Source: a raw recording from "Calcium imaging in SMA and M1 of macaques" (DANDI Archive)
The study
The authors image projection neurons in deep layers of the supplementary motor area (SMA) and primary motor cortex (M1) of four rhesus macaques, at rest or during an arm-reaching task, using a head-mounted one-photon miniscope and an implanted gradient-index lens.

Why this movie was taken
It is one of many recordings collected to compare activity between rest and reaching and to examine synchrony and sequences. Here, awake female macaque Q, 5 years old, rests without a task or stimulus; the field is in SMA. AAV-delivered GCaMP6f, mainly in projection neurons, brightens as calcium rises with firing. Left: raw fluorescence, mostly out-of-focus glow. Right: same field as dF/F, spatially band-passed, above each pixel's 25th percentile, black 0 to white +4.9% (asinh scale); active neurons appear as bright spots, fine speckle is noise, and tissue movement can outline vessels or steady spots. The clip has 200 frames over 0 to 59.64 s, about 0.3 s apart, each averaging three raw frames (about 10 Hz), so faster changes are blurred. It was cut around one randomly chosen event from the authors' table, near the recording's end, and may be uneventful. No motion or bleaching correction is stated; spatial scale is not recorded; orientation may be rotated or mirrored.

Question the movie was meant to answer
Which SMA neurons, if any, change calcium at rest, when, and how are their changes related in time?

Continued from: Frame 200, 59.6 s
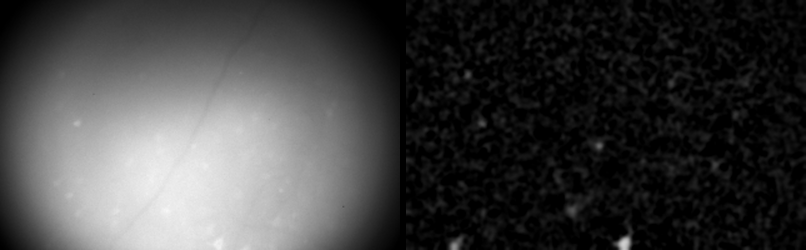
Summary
SMA projection neurons spike, calcium enters through voltage-gated channels, and GCaMP6f brightens until pumps and buffers clear the load. At rest, only a few visible neurons were clearly active at once. The vessel-side neuron held high calcium from 0 s, waned from about 22 s and neared baseline by 37.5 s. The edge cell, bright at 0 s, decayed over 6–10 s; the same cell (the far-margin neuron) fired again from 32.4, 36.6–36.9 and 49.8–50.0 s. The third neuron had one long activation, from 3.6 s. A separate fifth neuron, about two soma widths from it, fired near 14.4, 26.4, 30.6 and 55.7 s. The fourth fired repeatedly, near 6–8, 16.5, 20–21, 28.5, 37.5, 45, 54 and 59 s. A cell beside the vessel burst at 24.3, 31.8 and 35.7 s. Another soma rose briefly near 44 s. Probable dendrites filled and cleared near 15, 40 and 57–58 s. Tapered somata often lost their processes first, as expected if thin dendrites clear calcium faster.

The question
Partly answered. At least six neurons clearly changed calcium at rest: the vessel-side cell, the edge or far-margin cell, the third, the fourth, the fifth and the cell beside the vessel. Strong onsets were mostly staggered by seconds, with no secure population-wide synchrony. One exception is suggestive: weak sources rose with the fourth neuron. A wide source across the vessel matched it at 6.3, 7.8 and 12 s, another at 29.1 and 45.3 s (its only two clear rises), and a small one on its own side near 6.6, 16.4, 20.1 and 28.8 s. The first two matched better than almost all time-shifted comparisons. These pairs were picked after the fact, and one other recording of the same field, where the fourth fired only near the end, did not confirm them. The fourth and fifth rose in either order, so no fixed sequence is shown. Spike timing within 0.3 s remains unresolved.

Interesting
1. The vessel-side neuron stayed high for over 20 s, then fell to baseline. It could have fired persistently, or handled calcium slowly. General bleaching is unlikely, because the fall began late and most steady somata kept their raw brightness. In a reaching-session recording of the same field, the cell rose from baseline, held a plateau for about 30 s and fell again, so such plateaus recur and are reversible. Paired electrophysiology or a calcium-insensitive reference label would separate the causes.

2. Long strands brightened and faded within about two seconds (14.4–16.2, 40.2 and 57.2–58.7 s). They may be apical dendrites loaded by back-propagating or dendritic spikes; calcium signals from apical dendrites have been imaged in macaque motor cortex (PMC8211867). Confidence is moderate: whole-field drift was too small to explain them, the beaded strand leaves the vessel and lit up twice, and the pair at 40.2 s follows no dark vessel. Two-photon imaging with a vascular dye would separate dendrites from vessels.

3. Decay speed differed between cells: the far-margin neuron took about 4 s to halve after each of two bouts, the cell beside the vessel 1–2 s. Different firing after the peak or different calcium buffering could explain this; confidence in the cause is low. Evoking matched spike bursts in identified cells would test it.

